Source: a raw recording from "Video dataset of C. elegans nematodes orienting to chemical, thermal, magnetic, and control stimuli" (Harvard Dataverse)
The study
The authors film groups of worms on agar in six conditions and use machine-vision centroid tracking to compare their behavioural strategies in chemical, thermal or magnetic gradients and in controls.

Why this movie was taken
It is one of several repeats of the control for the chemotaxis and thermotaxis assays; no stimulus is applied. Nominally 20-30 wild-type (N2) day-1 adults are placed in a droplet at the centre of a 10 cm agar square and can crawl away only once it is absorbed, at an unrecorded time. There is no fluorescent marker: worms are small bright curves in a greyscale USB-microscope view, without the tracking overlay. Only the central ~36 mm is seen (roughly 56 µm/pixel, inferred). 360 frames, 5 s apart, about 30 min (inferred; no clock). Body undulations are not resolved; worms can merge in clumps and leave or re-enter the view. Background subtraction and dimming weaken worms that stay put for nearly the whole movie and leave dark halos around clumps. Fixed grid lines and dark marks are taken to be plate features, reflections or pen marks of unknown meaning.

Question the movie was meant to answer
Without an applied stimulus, how do the worms move and distribute over time, and is any direction favoured?

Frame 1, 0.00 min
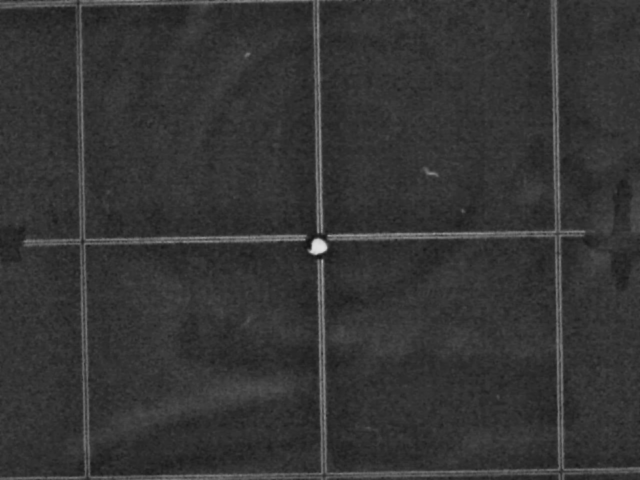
The system is a small population of adult *C. elegans*, nominally 20-30 wild-type hermaphrodites about 1 mm long, each steering itself across bare agar. A worm crawls by passing dorsoventral bends along its body: motor neurons contract body-wall muscle on one side while the opposite side relaxes. From other work, off-food worms string together forward runs, reversals and sharp omega turns. Sensory neurons such as AWC, ASE and AFD, acting through interneurons such as AIY, AIB and AIA, adjust how often they turn. A gradient biases that turning; without one, the search should spread worms without a preferred heading, often with frequent turns at first and longer runs later. This control tests that baseline, and also whether unintended cues from plate, light or neighbours skew it.

For now the population is almost entirely undispersed: nearly all the visible worm signal is one compact mass about 1 mm across at the release point, too dense to count individuals. The worms are probably still held by the droplet's surface tension, though a small tail at the mass's edge may be one body protruding. A faint worm-sized curve about 7 mm away could be an early leaver or debris; only movement will tell. One frame shows no directional preference.

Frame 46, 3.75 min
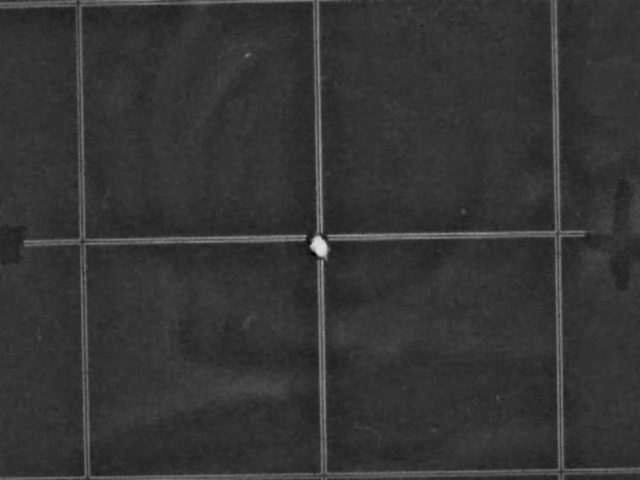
The released population is still held together, but its members are clearly active. Worm-length projections, the longest around 1 mm, reach out of the mass on different sides in bursts, around 1.4-1.9, 2.4-2.7 and 2.9-3.4 min, and between bursts the mass is compact again, as it is at 3.75 min, when no separate worm is visible on the agar around it. Probably the bodies push outward by bending, but the meniscus of the remaining water pulls them back; in other work, water films hold touching worms together against the force of their muscles [PMC6379388]. Entanglement could add to this. Social clumping is less likely, because N2 carries the solitary form of the neuropeptide receptor NPR-1.

The faint curve is now shown to be a live early leaver. In its first 40 s it shuttles, changing direction sharply several times, so a path of about 9 mm gains it only about 3 mm. It then runs nearly straight for about 8 mm in 35 s and leaves the view soon after 1.25 min. Its pace is about 0.24 mm/s in both phases, so turning, not slow crawling, kept it local at first: reversals or turns, then a sustained run, the two modes expected off food. One worm's exit does not show a preferred direction.

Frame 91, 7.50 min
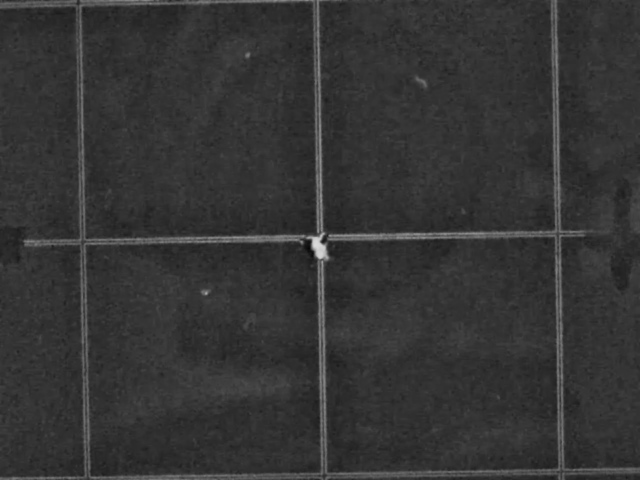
The population has begun to escape the release site, though most of its members are still in the central mass. After 4.3 min the mass keeps changing outline as bodies bend and loop out on different sides. The first separations are brief: between 6.00 and 6.17 min two bodies lie clear of the mass, about 2 mm out, yet by 6.25 min both are back. By 6.83 min another worm lies free about 4 mm away, and several others splay from the edge; one of these also gets away by 6.92 min. By 7.50 min the two free worms lie roughly 11 and 7 mm out, on widely divergent headings.

Both have already reoriented. The farther one runs straight to about 9 mm at near 0.24 mm/s, then veers by roughly 75 degrees near 7.2 min and keeps going. The nearer one reaches about 8 mm, appears compact at 7.42 min and then starts back, as after a reversal or tight turn.

Probably the agar is absorbing the water unevenly, weakening the meniscus so that undulating bodies gain grip and break free one by one, while remaining film draws others back. The mass itself is more ragged, with dark patches probably marking vacated spots. Two leavers are too few to judge any directional bias.

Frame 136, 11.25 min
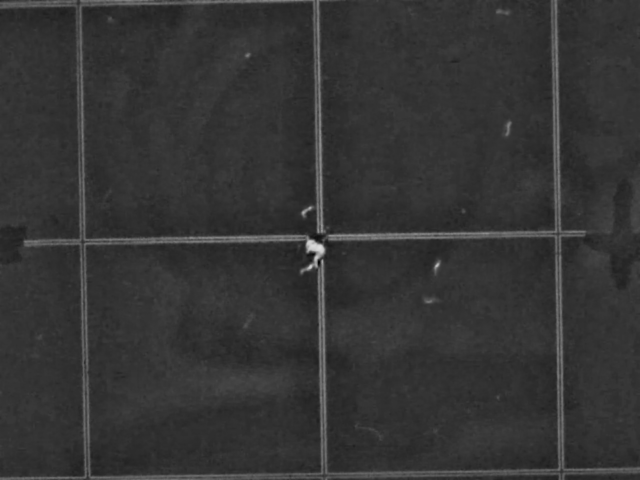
The population has moved from occasional escape to steady leakage: droplet-bound worms are becoming independent crawlers, though a core remains. At 8.17 min the mass stretches toward one side, where several bodies soon separate, but some are back in it by 8.84 min. By 9.33 min it splays into distinguishable worms on several sides, and about six are free, against two at 7.50 min. It then tightens again, so release is intermittent. Probably the thinning water film lets peripheral worms gain traction while still binding the centre, and the neighbours they leave get pulled back together.

Free bodies often show the S-shaped bends of crawling. One beside the mass at 8.75 min is sharply V-bent, perhaps reorienting. Roughly five are clearly free at 11.25 min; the count has plateaued because worms both leave the view and turn back. At least two exit, whereas one runs about 6 mm out and is back at the mass by about 9.8 min, and another comes from 14 mm out to within 7 mm. Such turning fits off-food local search.

Worms travel on divergent headings, but about three quarters of free-worm sightings fall in the half toward which the mass stretched. That may reflect where the film broke first and repeated sightings of a few individuals, so it does not establish a directional preference.

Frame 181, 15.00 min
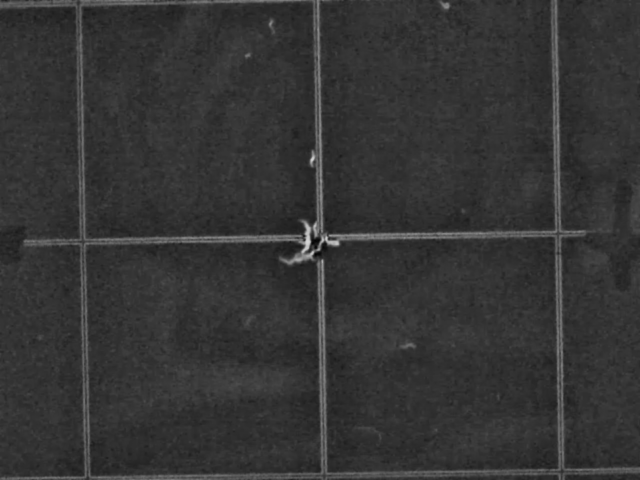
The worms are now undoing the clump itself, not just leaking from its edge. By about 12.3 min the still dense mass has slid partly off the release point as a crescent; between 13.8 and 14.33 min it opens into radiating bodies around a dark gap. By 15.00 min it is a loose network about 3.4 mm across, with strands longer than one worm, so several bodies still lie end to end or side by side. Probably the droplet is nearly absorbed: bodies now grip agar, while thin water films still stick neighbours together. The dark centre fits vacated ground, though background subtraction exaggerates it.

Only about four or five worms are clearly free at any one time, even as the core thins, because leavers are lost in two ways. Some cross the field's edge, but others come home: one returns from nearly 11 mm out to within 2 mm by 13.1 min and then lingers beside the core for about 35 s, and another goes out nearly 5 mm and is back by 14.84 min. Turning during local search, perhaps with residual moisture at the core, could bring them back.

The previously favoured side keeps the majority of free worms in most frames, although the final four are evenly split, 5-15 mm out. So few individuals, seen repeatedly, do not show a directional preference.

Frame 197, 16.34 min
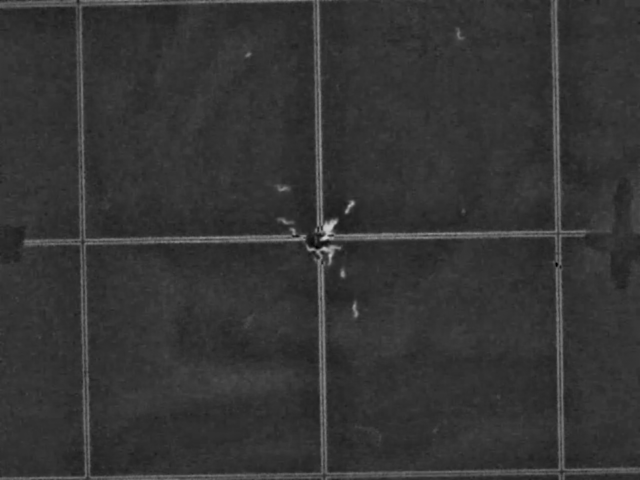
The population has entered a burst of release, and free worms are showing reorientation as well as outward running. The core briefly tightens at 15.42 min, then sheds worms on several sides. By 16.34 min about six are clearly free, five of them only 2-5 mm out, and the remaining bodies ring a dark gap. Probably little liquid now restrains them, though bodies still touching suggest residual films or entanglement.

One probable individual ran about 3 mm farther out in 15 s, then almost reversed its heading by 15.42 min before veering sideways, at roughly 0.2 mm/s. A second, near the field's edge, came several millimetres back toward the release point by 15.67 min. Such turns fit off-food local search, although the omega bends or reversals behind them are not resolved. Return visits also mean that the free count does not simply add up departures.

New leavers fan out on opposing bearings, with one quarter empty, too few to show a bias.

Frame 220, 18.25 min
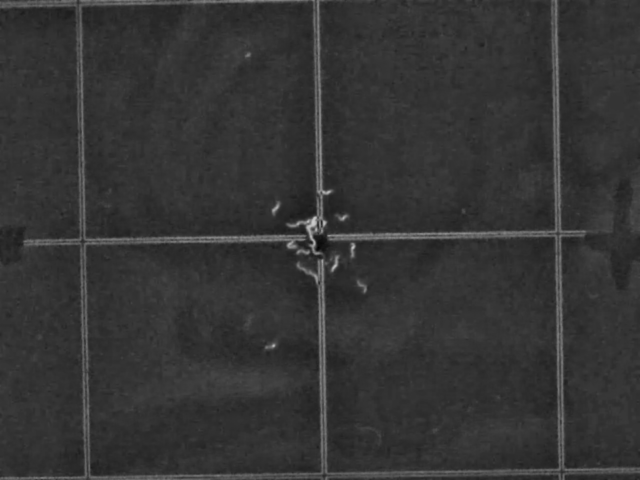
The population is cycling between release and return before loosening again, so departures are not one-way. Two worms about 4-4.5 mm out at 17.34 min both head inward over the next 15 s, at roughly 0.2 mm/s, and by 17.59 min lie about 2 mm out beside the core's rim, where nearly all bodies are then gathered. Neither stays: within about 20 s both are moving away again, one after skirting the rim to a different side. Turning back and then setting off afresh fits off-food local search better than capture by the droplet, though residual moisture or worm-derived chemicals might also draw them; that is a guess. Such returns, as well as exits from view, keep the free count low.

By 18.25 min about seven worms are clearly free, mostly within 4 mm, while strands of touching bodies still edge vacated ground. One hooked body beside them may be reorienting. The farthest of this group, probably a worm last seen about 2-3 mm out, is now 6-7 mm away, implying a 0.2 mm/s run.

Worms now occupy all quarters, including the one empty at 16.34 min, but about three quarters of free-worm sightings in this interval fall in one half, so the spread is not even.

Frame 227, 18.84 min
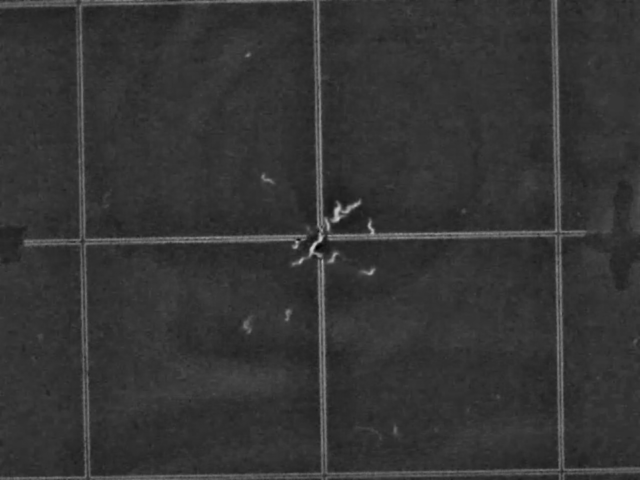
The worms are now using both modes of search while the remaining group divides. One runs almost straight from about 4 to 11.5 mm out in 35 s, roughly 0.24 mm/s, whereas two others turn back. The farthest at 18.25 min, probably tracked throughout, goes outward until about 18.5 min, then retraces some 3 mm inward at near 0.2 mm/s. Another advances to about 5 mm, then loops back and sideways. Such a mix of long runs and reorientations is expected when turning is stochastic, though reversals and omega turns are not resolved.

Several bodies shift about 2 mm off the original core and stay tangled for roughly 25 s, briefly bridging back to it. Because they stay touching there, worm-to-worm films or collisions probably help hold them, not just the shrinking droplet.

By 18.84 min the core is mostly a strand with a few bodies, and about seven worms are free on varied bearings. The longest run is one worm's choice, not evidence of a favoured direction.

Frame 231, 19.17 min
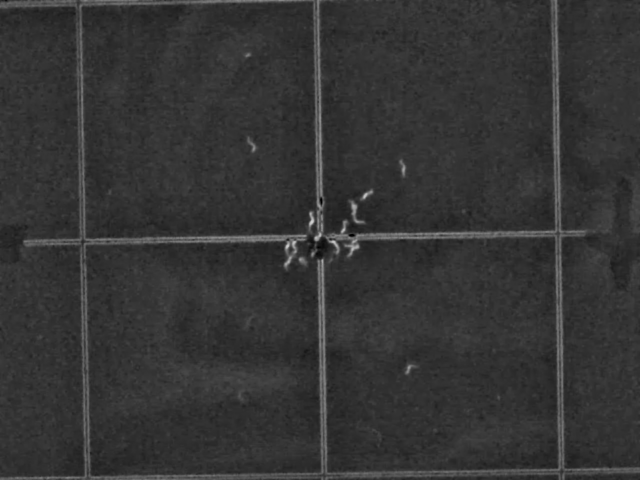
The population has moved past the compact-core stage: the strand tying an off-centre tangle to the core comes apart within about 10 s. At 19.00 min a chain of bodies still links the two. By 19.09 min that tangle has become separate worms, and by 19.17 min distinguishable bodies, some still in touching pairs, surround largely vacated ground. Worm-to-worm films therefore hold only weakly now; the droplet is probably nearly gone, so each body's undulation can outpull its neighbours.

Free worms still mix runs with returns. One goes from 3 to 6 mm out at about 0.17 mm/s, and a fainter one probably runs 6 to 10 mm. Another steps briefly inward, then heads out again. The earlier long runner, if the same individual, barely moves for 5 s, then comes back from 11.5 to about 9 mm, as a reversal or turn would produce, though neither is resolved. Two nearer worms also rejoin the core's edge.

Opposing outward and inward headings show no consistent bias.

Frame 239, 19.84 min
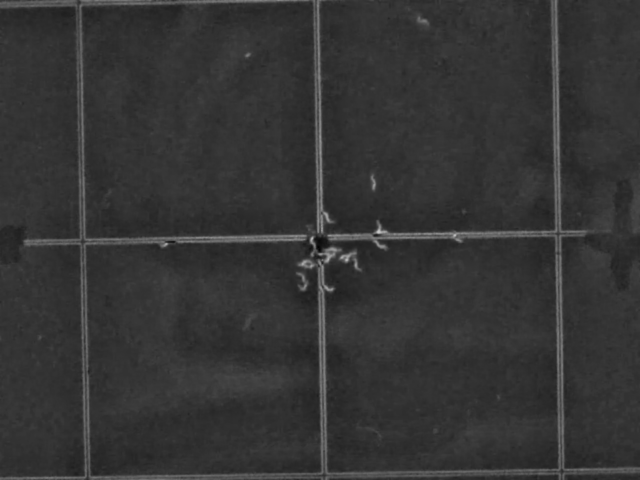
The worms are now exploring singly far out, while those still near the release site keep meeting and separating. Three far worms show three strategies. One runs from about 6 to 14 mm out in 40 s, with small heading changes, near 0.2 mm/s. Another, at about 9 mm, reaches 11 mm and then curves back to 8 mm without slowing. A third barely moves for 5 s, comes in to 5 mm, then sweeps outward to 9 mm. The gradual arcs look like curved runs, not sharp omega turns. A faint worm, probably last interval's 10 mm runner, returns to about 5 mm by 19.59 min.

The separation at 19.17 min was not final: several bodies touch again by 19.42 min, then fan out by 19.75 min, leaving loose tangles. Chance encounters during returns, plus thin films, probably explain this better than trapping by the droplet.

The inner group's shape shifts, but one half of the field holds most of the free worms in every frame. With inward and outward headings mixed, this is uneven distribution, not yet evidence of directed travel.

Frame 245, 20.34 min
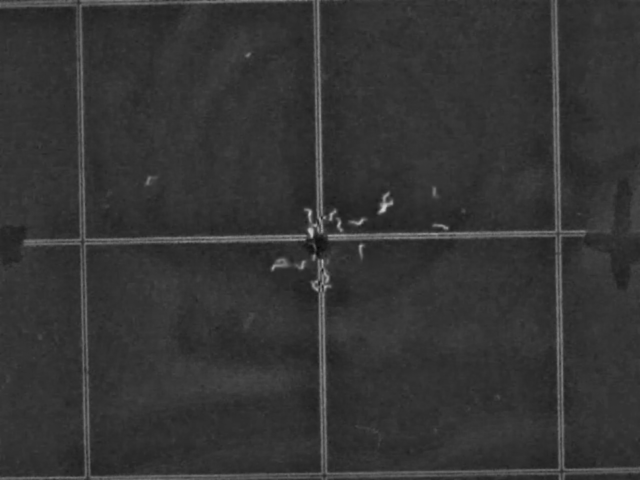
The worms are now mostly single crawlers, and one gives the clearest sign yet of a sharp reorientation. The worm that had curved back to 8 mm runs nearly straight for 15 s at about 0.3 mm/s, appears as a compact spot at 20.17 min, then heads back almost the way it came. That sequence fits an omega turn, in which strong bending brings head to tail, though the coil itself is not resolved. A neighbour goes out to about 7 mm, reverses heading and returns to 4-5 mm at a similar speed, meeting an outbound worm by 20.34 min. Another, about 9 mm out on the opposite side, swings roughly a right angle and runs on at 0.2 mm/s. The 14 mm runner leaves the view by 20.25 min.

Around the vacated core, touching bodies regroup within seconds, so contacts are probably brief collisions or weak film bridges. About half the visible worms now lie in one quarter, which has been the fullest since about 19 min, but some there are heading inward, so the skew does not show a preferred direction.

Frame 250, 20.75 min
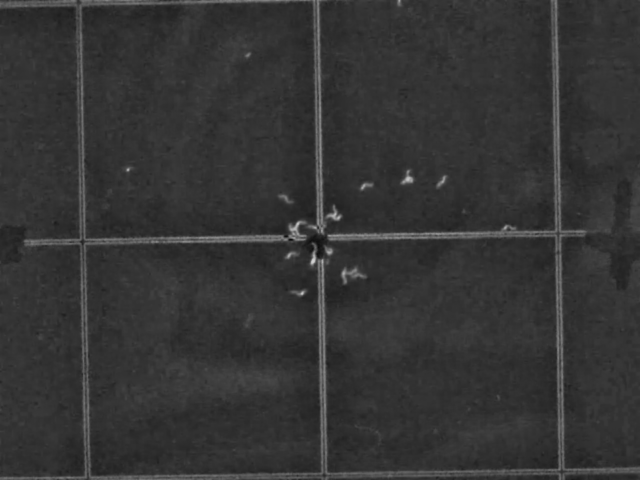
The worms keep searching near the release site rather than streaming away, by mixing runs with reversals or turns. One runs steadily from about 7 to 11 mm out in 20 s, near 0.2 mm/s, then shifts slightly back, perhaps starting a reversal. On the opposite side, the worm about 10 mm out slows within 10 s, largely reverses its heading, then accelerates outward to about 11.5 mm. Another shuttles over roughly 3 mm, changing direction at least twice; the underlying bends are unresolved.

Two worms about 5-6 mm out stay in contact or nearly so, separating by 20.67 min and apparently touching again by 20.75 min. Another small tangle forms about 3 mm out on a different bearing. Because these contacts lie well beyond the droplet's site, repeated collisions or thin films carried on the bodies explain them better than leftover liquid. Near the core, bodies converge at 20.59 min, then fan out.

A possible re-entering worm shows at the field's margin. The crowded quarter persists, but its worms shuttle more than they advance, so no heading is favoured.

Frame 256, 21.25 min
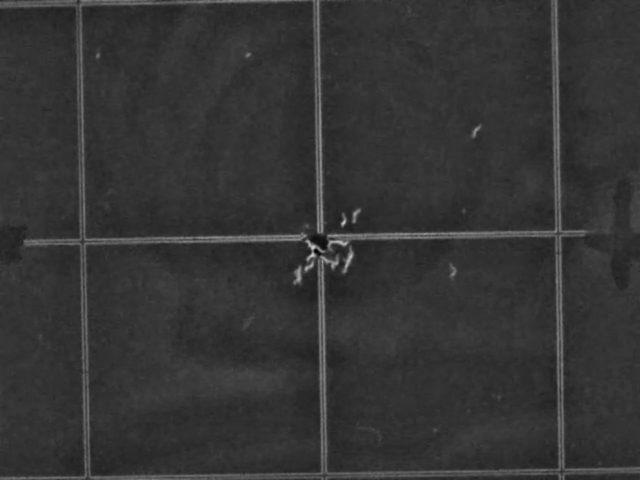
The population swings back toward the release site, reversing much of the recent spread: searching worms return on several bearings and meet others there. The touching pair 5-6 mm out in the crowded quarter separates by 20.84 min. One partner heads straight in, while the other first reaches about 7.5 mm, then turns back at roughly 0.24 mm/s. Worms on the other sides also converge, and by 21.17 min several form a dense bundle at the core's rim, which splays within 5 s. That rapid loosening again favours collisions or weak films over droplet trapping. Clustered returns could be chance local search, though residual moisture or worm-derived cues might contribute.

Long runs continue nonetheless. The faint worm opposite the crowded quarter runs nearly straight from about 11 to 16 mm out at 0.22 mm/s. Another swings inward, reverses heading near 20.92 min and runs out to 11 mm. A third slows almost to a stop after an inward run, then changes course, as in a pause before reorientation.

The crowded quarter thins to about three worms, mainly because its occupants came in, but it still holds about half of the few worms clear of the core. The skew has weakened without switching sides.

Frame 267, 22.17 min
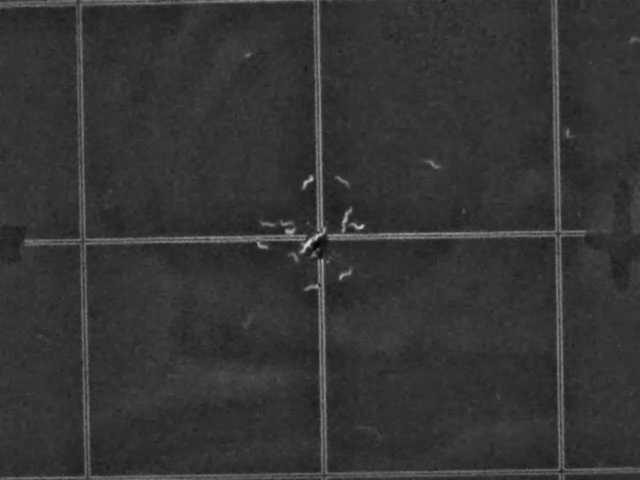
The population has spread again, and about eleven mostly separate worms now ring the release site within about 4 mm. With two or three farther out, this is the largest number of visibly free worms so far. At the core, only a strand of probably one or two bodies and faint traces border vacated ground, so little liquid can still bind them. Brief contacts continue: one pair about 2-3 mm out lies side by side, almost in place, for some 20 s from 21.42 min, then slides end to end and has parted by 22.00 min, after about 30 s in contact. A chain at the core's edge forms by 22.00 min and separates by 22.17 min. Water films are a likely cause of such pairing.

Long runs and reorientation coexist. One worm travels a curved path of about 13 mm at 0.24 mm/s, ending about 15 mm out. Another arcs around the core to nearly 8 mm. Two distant worms leave the view on different bearings. A hooked body beside the core at 21.59 min may be turning, while a cluster about 4 mm out largely draws back inward.

The remaining far runners share a quarter, but the inner worms surround the core, so no population-wide bias is evident.

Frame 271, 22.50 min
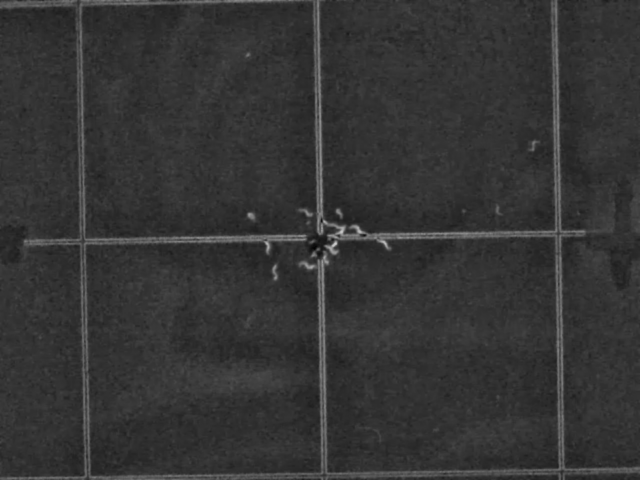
The worms keep reshuffling around the release site without spreading farther: about ten bodies still lie within roughly 4 mm. The strand bordering the core shortens to a single curved body by 22.25 min. By 22.50 min only faint traces remain inside the vacated ground, so the original clump has essentially dissolved. Contacts form elsewhere: bodies line up end to end beside the core at 22.42 min and partly separate 5 s later, again favouring collisions or weak films.

Turning probably keeps these worms local. One below the core skirts it to reach the adjoining side, and others come inward. Hooked or U-shaped bodies above the core at 22.25 and 22.34 min suggest sharp bends, though no complete omega turn is resolved.

The two far worms behave differently. One runs from about 8 to 10 mm out at nearly 0.3 mm/s, then almost stops in the last 5 s. The other comes in from about 15 to 13 mm, turning near 22.34 min. The inner headings remain mixed, and two far worms sharing a quarter do not establish a bias.

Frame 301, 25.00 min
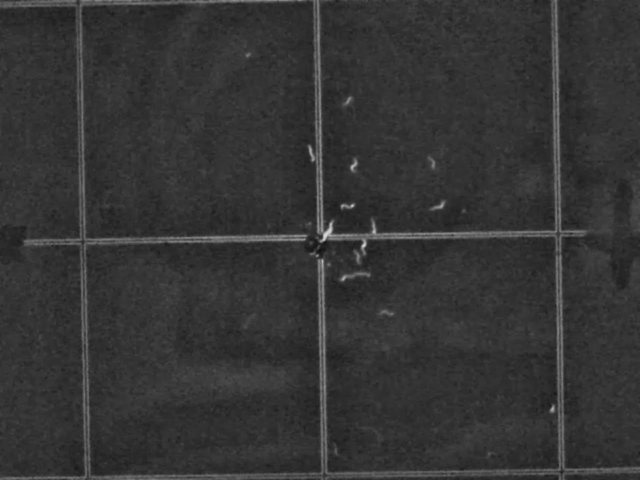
The worms alternate between gathering at the release site and spreading out, and end more dispersed than they began. By 22.92 min most inner worms lie on one side of the core. By 23.34 min several touch in a chain along its rim, and by 24.17 min about half a dozen bodies crowd the opposite side. By 24.59 min many again ring the core, with bodies inside the vacated ground, so the original clump has dissolved but its site is still revisited. Probably reversals and turns keep returning worms there, although residual moisture or worm-derived cues could help.

Some individuals link the two states. One comes in from about 14 mm to 4 mm by 24.34 min, passes the site and is 11 mm out on another bearing by 25.00 min. Another leaves the core's neighbourhood on a long curving path to about 16 mm, and a third runs out about 9.5 mm, turns back, then heads out again.

By 25.00 min about a dozen separate or loosely paired worms extend 2-8 mm out. A thick body at the rim is probably two worms side by side.

Nearly all now occupy one half of the field. Close to the core the crowding switched sides, but beyond 2 mm that half held the majority in almost every frame of this interval. A weak unintended cue is therefore possible, as are repeated sightings of worms that happened to go the same way.

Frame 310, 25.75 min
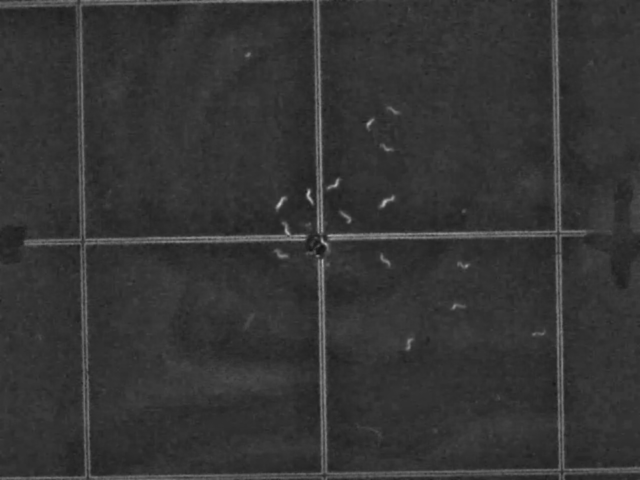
The worms are now close to their most dispersed state, with about fifteen separate bodies in view, yet long runs lead inward as well as outward. The worm 16 mm away comes in almost straight to about 9.5 mm in 30 s, near 0.24 mm/s, then veers and slows. Another, probably re-entering the view, goes from about 12 to 8 mm out. A third probably runs from 7 to nearly 14 mm and bends round through an arc. Another moves out to about 10 mm by 25.34 min, then doubles back, as a reversal or omega turn would produce.

Near the core, bodies crowd together at 25.34 min, regroup on another side by 25.67 min and fan out within 5 s, again favouring collisions or weak films.

Several inner worms have moved into the previously empty half, so the skew at 25.00 min has weakened. All the worms beyond about 5 mm still occupy the other half; because some are inbound, this is not clear directed migration, but a weak unintended cue cannot be excluded.

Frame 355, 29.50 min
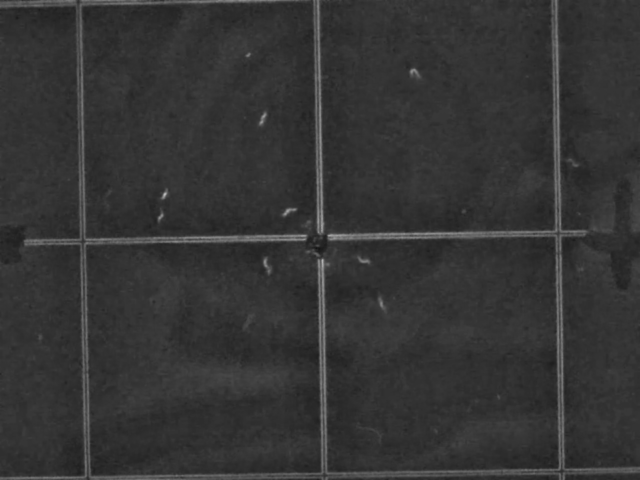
The worms spread more widely than before, briefly abandon the release site, and then come back to it. About sixteen are in view at 26.34 min; by 27.00 min none clearly lies within 2 mm of the core, and several have reached 10-13 mm. Longer forward runs probably drive this, as expected when off-food worms move from local to wider search. Turning still brings some back: by 27.67 min four worms lie within about 2.5 mm of the core, near 28.0 min one crosses the vacated ground itself, and around 28.3 min about six are 2-5 mm out. A hairpin-bent body 11 mm out at 29.50 min may be in an omega turn. Contacts are now few, fitting the loss of the binding film.

Only about nine worms remain visible at 29.50 min. Departures explain much of the fall: at least five worms cross the field's margins in the favoured half between about 26.4 and 28.6 min, one leaves elsewhere near 29.1 min, and a few come back into view.

At 27.00 min roughly six in every seven occupied the half skewed since 25.00 min, and that half keeps the majority in every frame until about 28.2 min. After that the two halves are nearly even, five to four at the end. Because the exits came mostly from the favoured side, they help erase the skew, so a weak unintended cue remains possible without being shown.

